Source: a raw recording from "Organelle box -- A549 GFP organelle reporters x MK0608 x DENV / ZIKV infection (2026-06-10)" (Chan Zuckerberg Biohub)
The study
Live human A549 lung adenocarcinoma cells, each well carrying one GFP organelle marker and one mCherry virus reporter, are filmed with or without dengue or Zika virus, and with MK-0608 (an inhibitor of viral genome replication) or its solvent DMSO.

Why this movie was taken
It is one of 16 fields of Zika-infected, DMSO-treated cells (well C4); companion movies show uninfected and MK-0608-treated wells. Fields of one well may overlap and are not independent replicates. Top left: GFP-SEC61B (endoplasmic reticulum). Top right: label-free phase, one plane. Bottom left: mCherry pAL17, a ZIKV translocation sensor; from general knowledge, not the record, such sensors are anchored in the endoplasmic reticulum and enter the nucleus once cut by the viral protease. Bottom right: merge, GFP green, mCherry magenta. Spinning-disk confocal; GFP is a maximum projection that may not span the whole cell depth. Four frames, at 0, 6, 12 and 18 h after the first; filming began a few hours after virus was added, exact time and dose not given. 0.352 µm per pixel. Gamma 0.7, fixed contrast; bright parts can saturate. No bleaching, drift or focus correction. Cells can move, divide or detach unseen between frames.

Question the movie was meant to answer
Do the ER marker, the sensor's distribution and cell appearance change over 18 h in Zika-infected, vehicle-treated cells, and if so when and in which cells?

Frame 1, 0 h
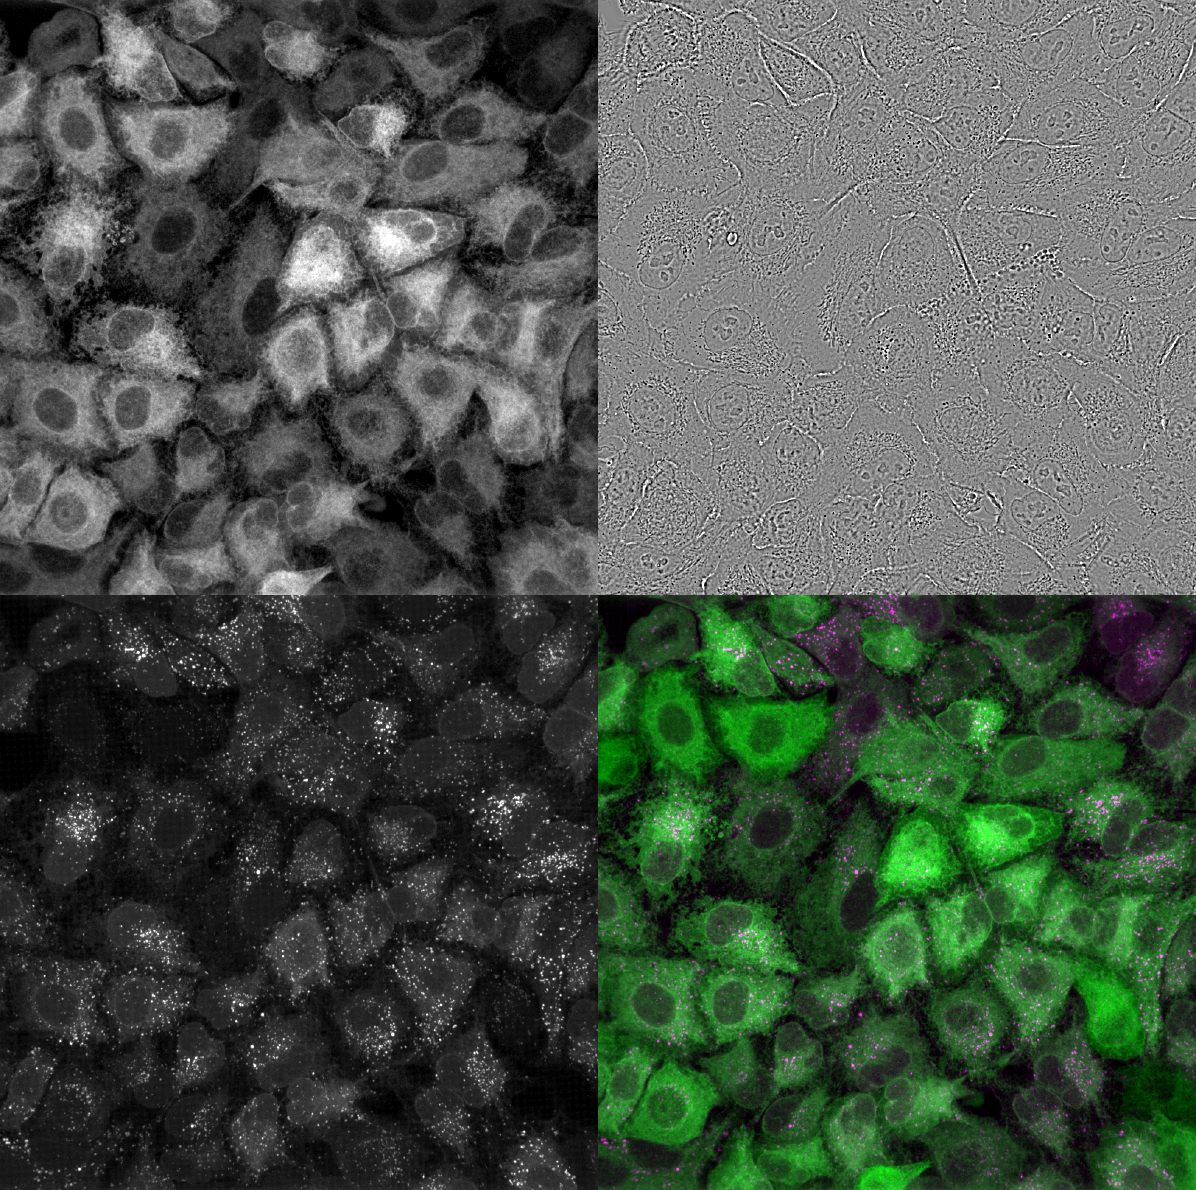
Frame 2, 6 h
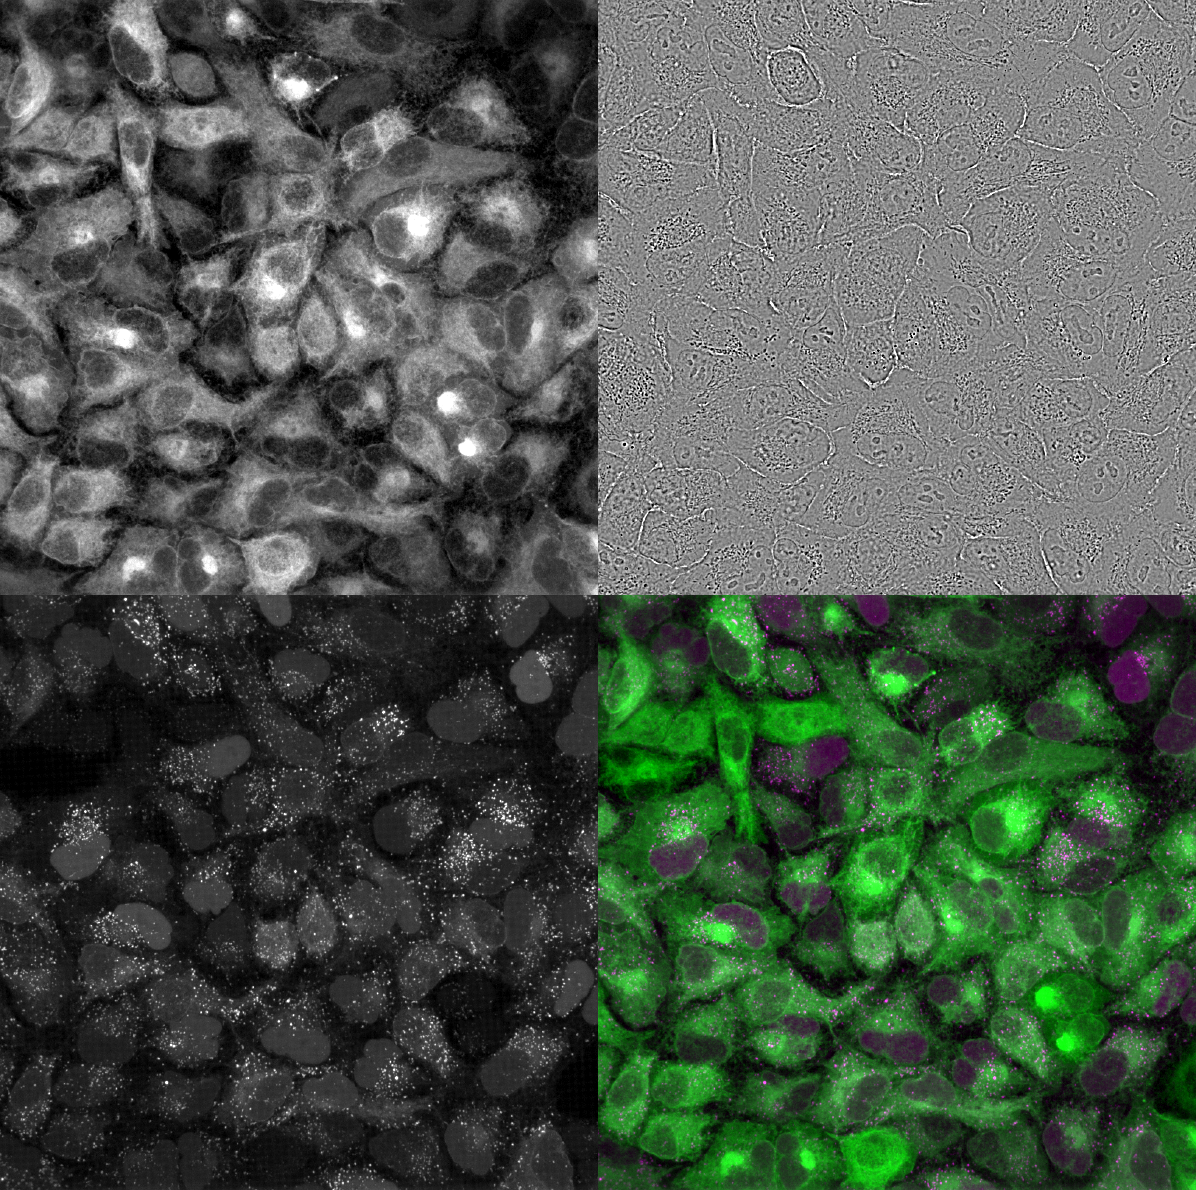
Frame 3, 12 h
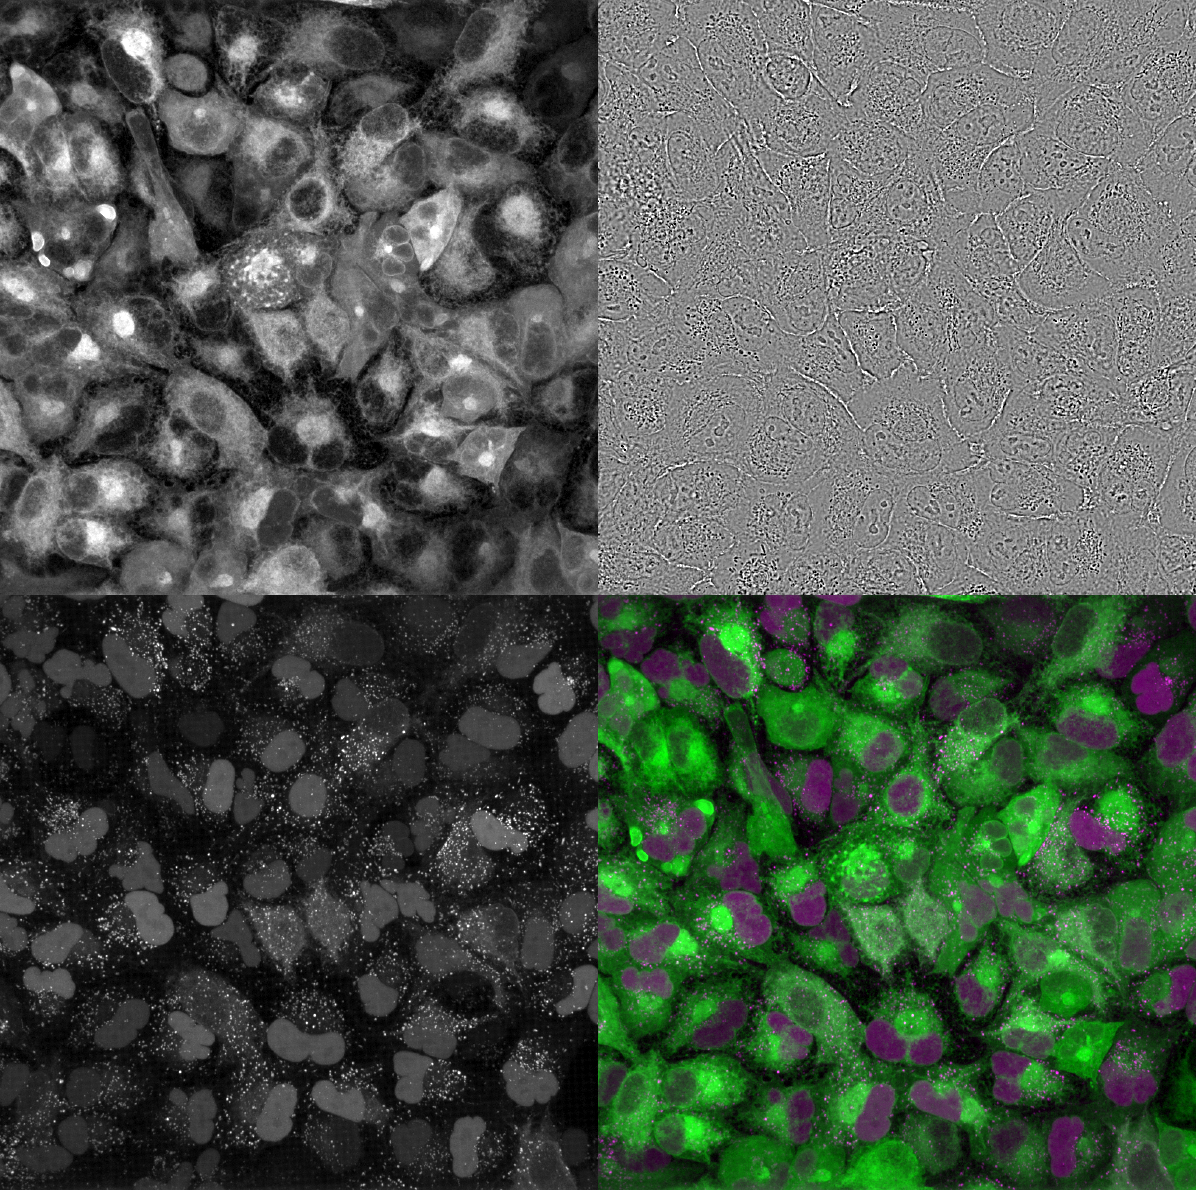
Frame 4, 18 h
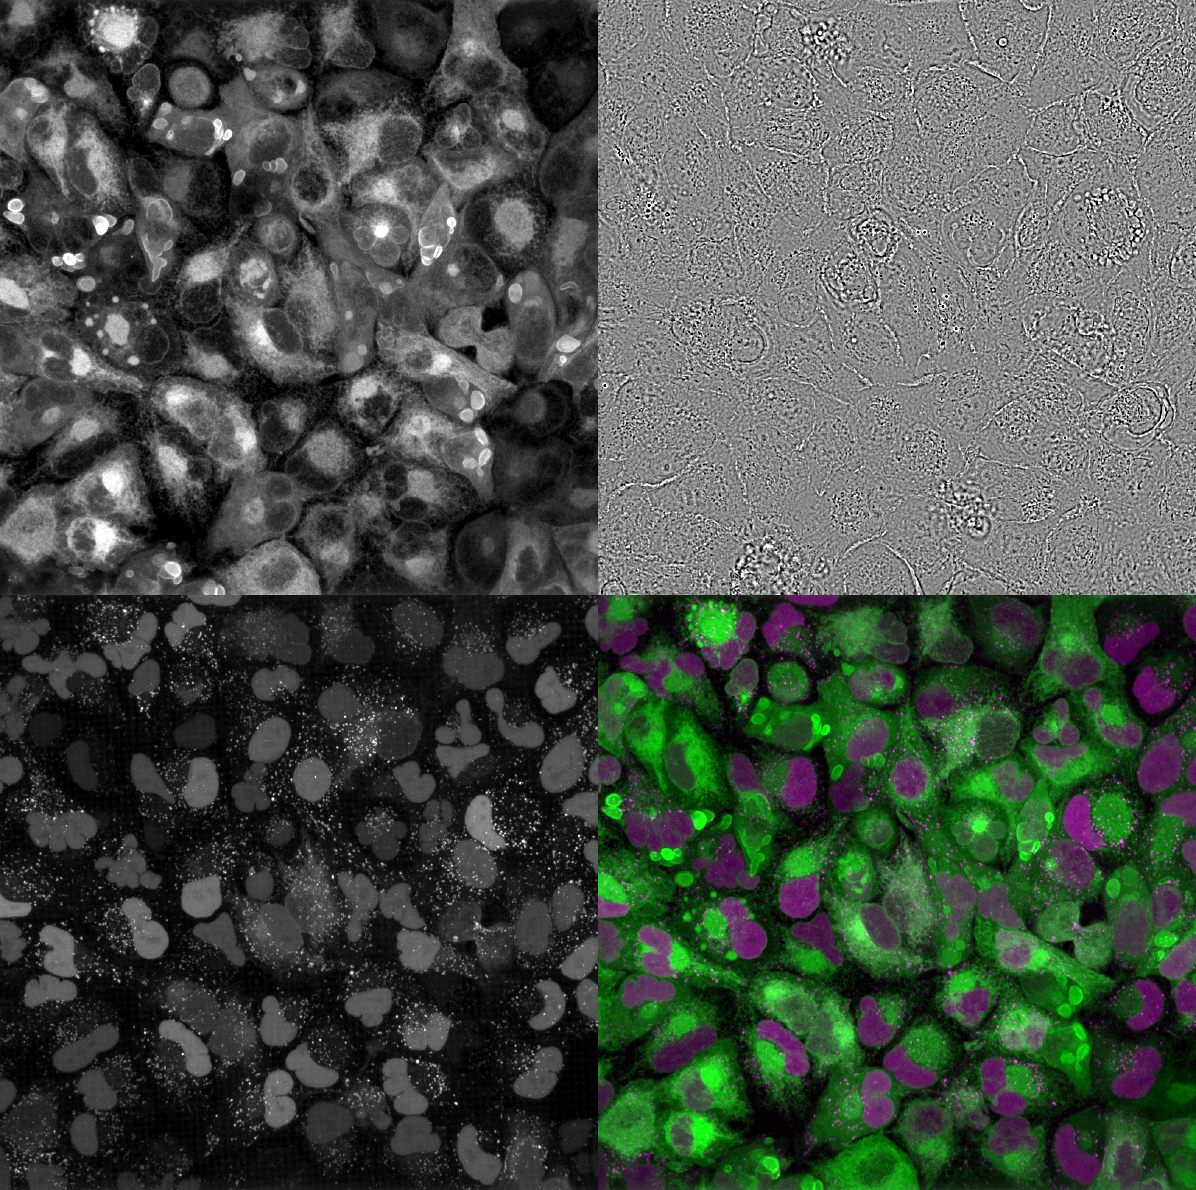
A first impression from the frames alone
SEC61B turns smooth and homogeneous, with thin nuclear outlines and one small bright spot. Frames: some cells lose the reticular texture. SEC61B becomes an even haze that nearly matches the nuclear area, so the nucleus shows mainly as a thin line, with one compact spot remaining. Established: SEC61B is tail-anchored with GFP probably on the cytosolic side, so cutting it off would give soluble GFP able to enter the nucleus. Inference: viral or host proteolysis of the reporter, failure of tail anchoring, or conversion of tubules to thin sheets above and below the nucleus could each give this look. If GFP is released, the ER marker itself is being altered by infection, and apparent shrinkage of a mass would need reinterpretation.

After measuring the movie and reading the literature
ER marker turns smooth late in Zika wells
In one Zika-exposed well, some cells change from a lacy pattern of a tagged endoplasmic-reticulum protein to an even haze reaching the cell edge with a bright spot or blob left behind; a label-hidden check scored this at 24 of 42 candidate places at 12-18 hours and at none of 24 in uninfected or antiviral-treated fields, but the cause is untested.

What the protein is doing is not decided by these data. Single sections, FRAP, permeabilisation, a GFP blot and a second ER marker are all missing, and every infected field comes from one well.

The appearance itself is real. In Zika-exposed, vehicle-treated A549 cells, some cells at 12-18 h show GFP-SEC61B as an even haze to a sharp border, with thin nuclear outlines and a compact spot or blob. An automatic search for smooth areas gave 75 places in six movies. Scored as shuffled, unlabelled crops, the full appearance was found at 24 of 42 late ZIKV places, 1 of 9 early ones, 0 of 18 uninfected and 0 of 6 with MK-0608. These are places rather than cells, some cells count twice, and I had seen several before. Before scoring, smooth places also occur in controls, and field 4_4 at 12 h is not above them, so the residue and border matter, not smoothness alone.

The two cells with large masses at 6 h were correctly followed: a sensor-dark cell at 0 h is replaced by two adjacent sensor-dark cells, most simply its daughters. In both, mass gives way to haze plus spot, then rimmed blobs. Their cytoplasm brightens from about 0.2 to 0.34-0.40 as the masses weaken, at a roughly constant total. Saturation and neighbours make this a suggestion of redistribution, not proof. It also excludes mCherry bleed-through there, but leaves their infection unreported. I do not extend the order of events beyond these two.

The proposed match of haze and nucleus is partial. All 12 smooth nuclei measured are darker than cytoplasm (N/C median 0.54), which disfavours freely diffusing GFP. Yet same-frame reticular nuclei are darker still (0.34, n=6), and uninfected ones 0.41 (n=9), so some nuclear entry or label above and below the nucleus remains possible. The projection could raise N/C and hide fine texture; it cannot by itself make the difference from controls processed identically. Defocus is unlikely, as outlines and spots are sharp. A pre-death response is open.

The record reports none of this. The nearest paper opened, PMC7708840, shows Sec61beta-GFP in a dense perinuclear crescent in fixed ZIKV-infected cells, and PMC10754076 shows live convergence of ER. Both match the mass stage. What I did not find in the passages read is the later smooth state. SEC61B was not named in the substrate-review passages searched. These were partial readings.

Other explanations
1. Viral or host cleavage releasing GFP (~20%). For: even haze, sharp edges, raised N/C in smooth cells, nuclear mCherry in many. Against: nucleus still darker than cytoplasm in 12 of 12 measured; envelope and residue remain. Needs a blot.
2. Failed insertion or extraction of intact protein (~30%). For: even filling. Against: the pair's total is roughly constant while the mass falls, which suggests movement of existing protein, but saturation and neighbours make that weak. Needs permeabilisation.
3. Sheets or fine ER fragments (~45%). For: dark nucleus, envelope label, rimmed blobs. Against: sheets alone do not obviously explain haze with no sparse margin. Needs single sections and a second ER marker.
4. Projection, defocus or display (<10%). Projection can blur a reticulum and raise N/C, and display resizing and compression smooth texture, but the controls had the same processing and gave 0 of 18; outlines and spots are sharp in the smooth cells, and medium-bright median CV is stable (0.17-0.18). No time averaging was used. It could create the apparent lack of texture in part, not the condition difference.
5. Rounded, mitotic or dying cells, or a general pre-death response. Two of the three early ZIKV loose hits are compact bright cells in 4_4 at 6 h; one loose hit is uninfected. Most late hits keep a residue in a flat cell, but stress caused by infection is not excluded.
6. Organised ER from weakly dimerising GFP: not seen in uninfected wells with the same marker, but could exaggerate the response.
7. mCherry bleed-through: excluded in the sensor-dark pair.
8. Well effect: cannot be excluded; one well per condition.

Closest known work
NEAREST: PMC7708840 (opened at search terms): Sec61beta-GFP in ZIKV-infected U87 cells, fixed at 48 h, STED; a dense perinuclear ER crescent overlapping dsRNA. Same marker type and virus; matches the mass stage. Left as new: a later live stage with even cytoplasmic haze, compact residue and rimmed blobs, which the passages read do not describe.
PMC10754076 (opened at search terms): live SIM of ZIKV cells from 16 to 28 hpi, ER marker RR-mNeonGreen; clusters converge perinuclearly, about 50% of ER. Same mass stage; no later dispersal in the passages read.
PMC9640912 (opened in part): cleavable ER-tethered reporter with ER-lumen marker in DENV-infected cells. Same sensor principle; no such haze in the part read (its live-imaging results were not read).
PMC13392929 (opened at search terms): review of DENV/ZIKV protease host substrates; lists FAM134B; no passage naming SEC61B was returned.
PMC11915877 (JEV NS1 concentrates ER) and PMC8026990 (stress-induced ER whorls with Sec61 complex): abstracts only, not opened.

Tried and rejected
Whole-field CV map: did not separate conditions. Patch counts at mean 0.30-0.45: controls up to about 100. Unscored wide-band clusters: common in controls, 4_4 at 12 h not above them. Of 42 late ZIKV places, 18 failed the strict score (several are masses or ordinary cytoplasm). Hand-placed patches overlap between smooth and reticular. Lag-2 covariance: too noisy. N/C as proof for or against soluble GFP: lower than 1 but higher than in reticular cells, ranges overlap. Pair totals: rough. Edge sharpness: a second smooth profile (cell at x~540) was gradual and crossed the nucleus, so uninformative. Phase overlay: borders visible in some cells only, not measured. Not opened: C_4_1, D_4_5, both MK-only fields (opening limit reached).

